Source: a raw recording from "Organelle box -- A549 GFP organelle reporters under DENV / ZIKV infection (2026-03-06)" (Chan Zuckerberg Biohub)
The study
Live A549 human lung adenocarcinoma cells, each well carrying one GFP-tagged organelle marker, were imaged in 3D every 6 h on a spinning-disk confocal, in two uninfected wells, a Dengue-infected well and a Zika-infected well per marker.

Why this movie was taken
It is one field of an uninfected control well (A4), one of 17 uninfected fields for this marker, collected for comparison with the infected wells; it was not chosen for any event. Left panel: GFP-tagged ATG101, a marker for autophagosome formation sites, as a maximum projection that may not span the cells' whole depth; gamma 0.7, fixed contrast, reduced in size, brightest parts can saturate. Right panel: label-free phase of the same field, one plane, reconstructed from brightfield. 0.353 µm per pixel. There are only 4 frames, at 0, 6, 12 and 18 h after the first frame, so cells can move, divide or detach unseen between frames. No correction for bleaching, drift or focus was added. No nuclear or membrane channel is shown. Fields of one well may overlap and are not independent replicates.

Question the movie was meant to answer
Without virus, how do the ATG101 signal and the cells' number, shape and arrangement compare from frame to frame over 18 h, if they change at all?

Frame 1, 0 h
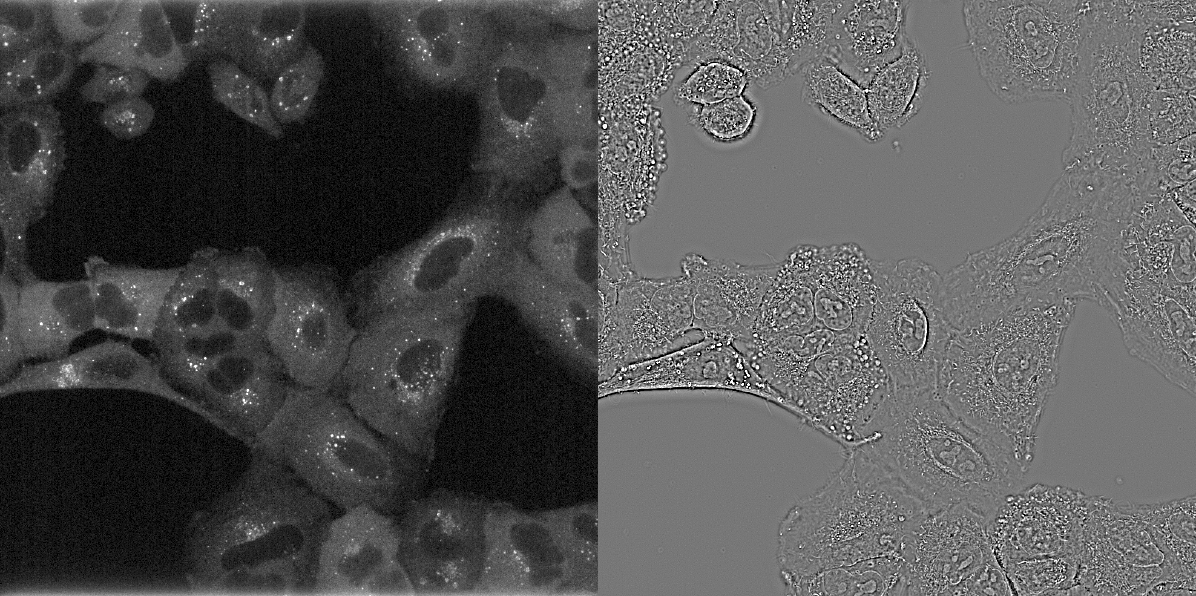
These are A549 lung epithelial cells, uninfected, growing as spread islands with bare substrate between them. ATG101 belongs to the ULK1 complex, where it pairs with ATG13 alongside FIP200 and the ULK1 kinase. In other work, active mTORC1 restrains this complex in well-fed cells, leaving most of it dispersed in the cytosol. When starvation or stress lifts that restraint, it gathers at ER-associated sites and starts autophagosome formation. Fed cells keep a low basal turnover, and this well sets that baseline for comparison with Dengue and Zika.

At 0 h the cells fit a basal state: ATG101 fills the cytoplasm diffusely, is much weaker over the nuclei, and forms small foci, often clustered beside the nucleus where the cell is thick and probably rich in organelles. Foci vary from a few to dozens per cell, so neighbours differ in assembly or expression. Some may instead be autofluorescent lysosomes or aggregated tag, and a snapshot cannot measure autophagic flux.

Most cells are flat and adherent, with broad margins facing the gaps. Two pairs of small, compact cells near the upper island may be recent daughters, though no division is seen. One central group holds several closely packed nuclei; without a membrane marker, tightly joined cells and multinucleate cells cannot be separated.

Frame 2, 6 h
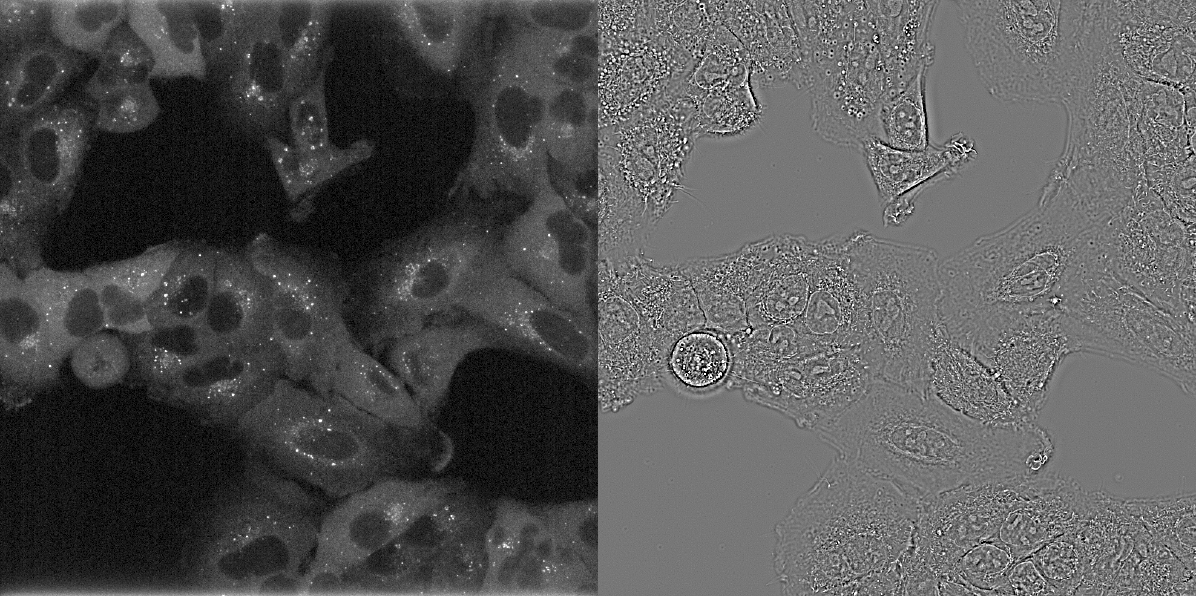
Over these 6 h the cells keep moving and probably dividing, while ATG101 holds its baseline of diffuse protein with scattered perinuclear foci. Foci stay near 3 per 100 µm² of cell area, with no field-wide gain that would suggest a shared starvation or stress response.

The elongated cell below the central group is gone, and a smooth, round cell about 20 µm across sits near its place, probably the same cell in mitosis. It shows no nuclear outline; its ATG101 is mostly diffuse, with an irregular weak centre where chromosomes may exclude it, and almost no bright foci. One study of early autophagy markers found that CDK1 represses initiation in mitosis (PMC7138195), which would fit, but another found that CDK1 phosphorylation of ULK1 and ATG13 promotes mitotic autophagy (PMC7282624). Rounding also shifts foci out of focus, and detachment or early death remains possible.

A second division probably passed unseen beside the right-hand gap: one broad cell with a single nucleus has been replaced by two compact cells pressed side by side, each with its own nucleus.

The left compact pair has flattened against the upper island, as daughters respreading would. The other pair's likely counterpart now extends two protrusions into the gap. In the central group, a faint seam between the upper two nuclei favours separate cells there.

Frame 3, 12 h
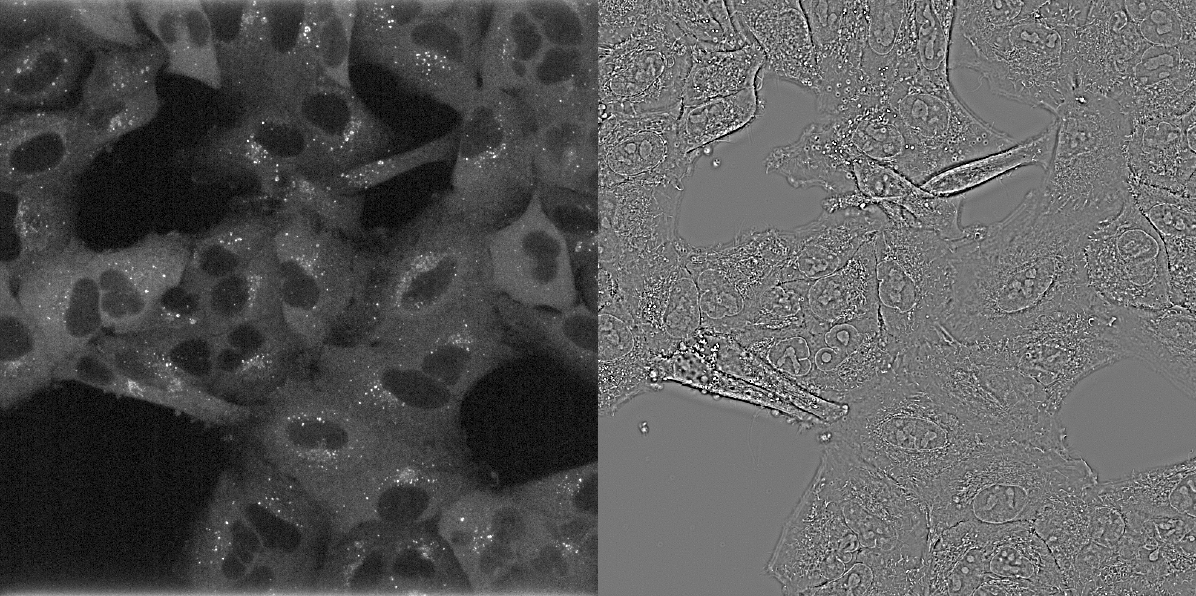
The islands are joining into a more continuous sheet while ATG101 stays at its baseline. Two upper cells have spread a broad, ruffled margin that now nearly meets the lower island, cutting the large upper gap apart, and a spindle-shaped cell bridges its remaining right part, so three separate openings are left. This cell and the thin one beside it are probably the earlier compact pair, now elongated. Actin-driven spreading into free space would explain this, with growth perhaps contributing. Cells now cover about four fifths of the field.

The round cell is gone. At the same margin lie what look like two narrow, thick cells side by side, plausibly its daughters respreading, which strengthens the mitosis reading. Division itself went unseen, and small blebs or debris around them keep stress or partial detachment possible. They show ATG101 foci again, as expected if initiation is restored after division (PMC7138195), although flattening also brings foci into view. The compact pair by the right-hand gap has flattened too, leaving two neighbouring nuclei within spread cytoplasm.

Elsewhere foci still cluster beside nuclei and vary between neighbours, at the same density per cell area as 6 h earlier. Increasing crowding has therefore not visibly triggered a field-wide autophagy response.

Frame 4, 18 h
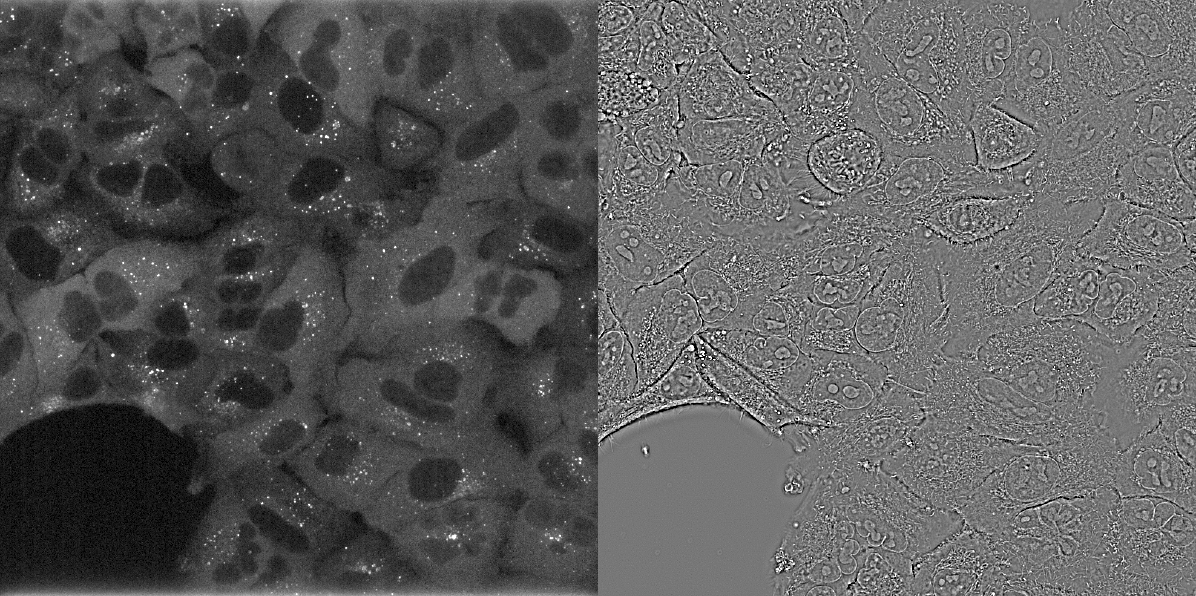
The uninfected cells have closed most of their free space, now covering about nine tenths of the field. The upper gaps have almost filled, with one small slit left, and the right-hand gap has shrunk to a narrow remnant, leaving one large opening at the lower left. Spreading and migration probably did most of this. More nuclei now crowd the field, so division may contribute, though cells could also have moved in from outside. The two narrow cells persist along the remaining opening, one now broader, so they stayed attached rather than dying. Together they have restored the smooth, concave margin that the single elongated cell held at 0 h, perhaps under actomyosin tension.

The elongated bridge is gone. Two compact cells nearby may be its former members, shortened as neighbours closed in. Beside the slit, a cell has rounded up and stays tethered by fine radial fibres. Its granular interior shows no nuclear outline, and its ATG101 is mostly diffuse with few foci. This fits mitosis with retraction fibres, although no chromosomes are resolved and partial loss of adhesion in interphase can also leave such fibres (PMC10165398).

Elsewhere ATG101 stays diffuse with variable foci. Their density per cell area is unchanged at about 3 per 100 µm², and they are no less clustered than before, so near-confluence has not brought a field-wide rise.

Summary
ATG101 works within the ULK1 complex, which in other work stays mostly dispersed in fed cells and gathers at ER-associated sites to start autophagosomes. In these uninfected A549 cells it remained diffuse in the cytoplasm, weaker over nuclei, with variable and often perinuclear foci from 0 to 18 h. This fits basal assembly, though foci do not measure flux.

The cell layer changed much more. At 0 h, islands surrounded wide gaps. By 6 h an elongated marginal cell was gone and a round cell lay near its place, while beside the right-hand gap two compact cells had replaced one. At 12 h two narrow cells lay where the round cell had been; both pairs are consistent with division but do not prove it. Meanwhile upper cells spread a ruffled margin across the central gap and a spindle-shaped cell bridged its remainder. By 18 h the upper gaps had nearly filled, the right-hand gap was a narrow remnant, and another round cell, tethered by fine fibres, had appeared. Spreading and migration probably drove closure, with division or arrivals from outside adding cells.

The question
The movie answers this partly. All four frames show the same broad ATG101 pattern. Detected foci rose in number only as the cells covered more area: their density stayed near 3 per 100 µm² of cell area, and diffuse brightness barely changed. Expression, shape, focus and projection depth limit what such counts mean.

Cell number and arrangement changed clearly. Covered area grew from roughly two thirds to nine tenths of the field, and nuclei counted by eye rose from roughly 40 to about 65, with lobed nuclei making both counts approximate. Separate islands became a nearly continuous sheet, best seen by comparing 0, 12 and 18 h. Individual shapes changed through rounding, elongation and respreading. The 6 h intervals hide division and migration, so their shares are unknown. One field cannot represent the well, and without infected wells it cannot show any viral effect.

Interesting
1. Gaps closed unequally. The upper and right-hand gaps nearly vanished, while the lower-left opening lost only about a quarter of its visible area. Its margin was smooth and concave at 0 h under one elongated cell, lost that form when the cell rounded, and regained it by 18 h with the two narrow cells. Taut marginal cells may resist advance, or fewer cells there were motile. The difference is clear; the cause is a guess, and in other epithelia concave edges carry actomyosin cables yet advance faster (PMC4510701). Faster imaging with an actin marker and myosin inhibition would test it.

2. Several cells seem to have lobed or multiple nuclei, including one beside the large opening at 12 and 18 h and a brightly expressing one near the right-hand gap at 18 h. Failed cytokinesis or abnormal segregation could produce these. I am moderately sure of the nuclear shapes, but not that each group belongs to one cell. DNA and membrane labels with lineage tracking would tell.

3. A paired-nucleus region at the left keeps brighter diffuse ATG101 than nearby cells in all four frames, suggesting stable expression differences, although cell thickness could contribute. Confidence is moderate. A volume marker and tracking would separate these, and bafilomycin with LC3 would test whether expression alters flux.

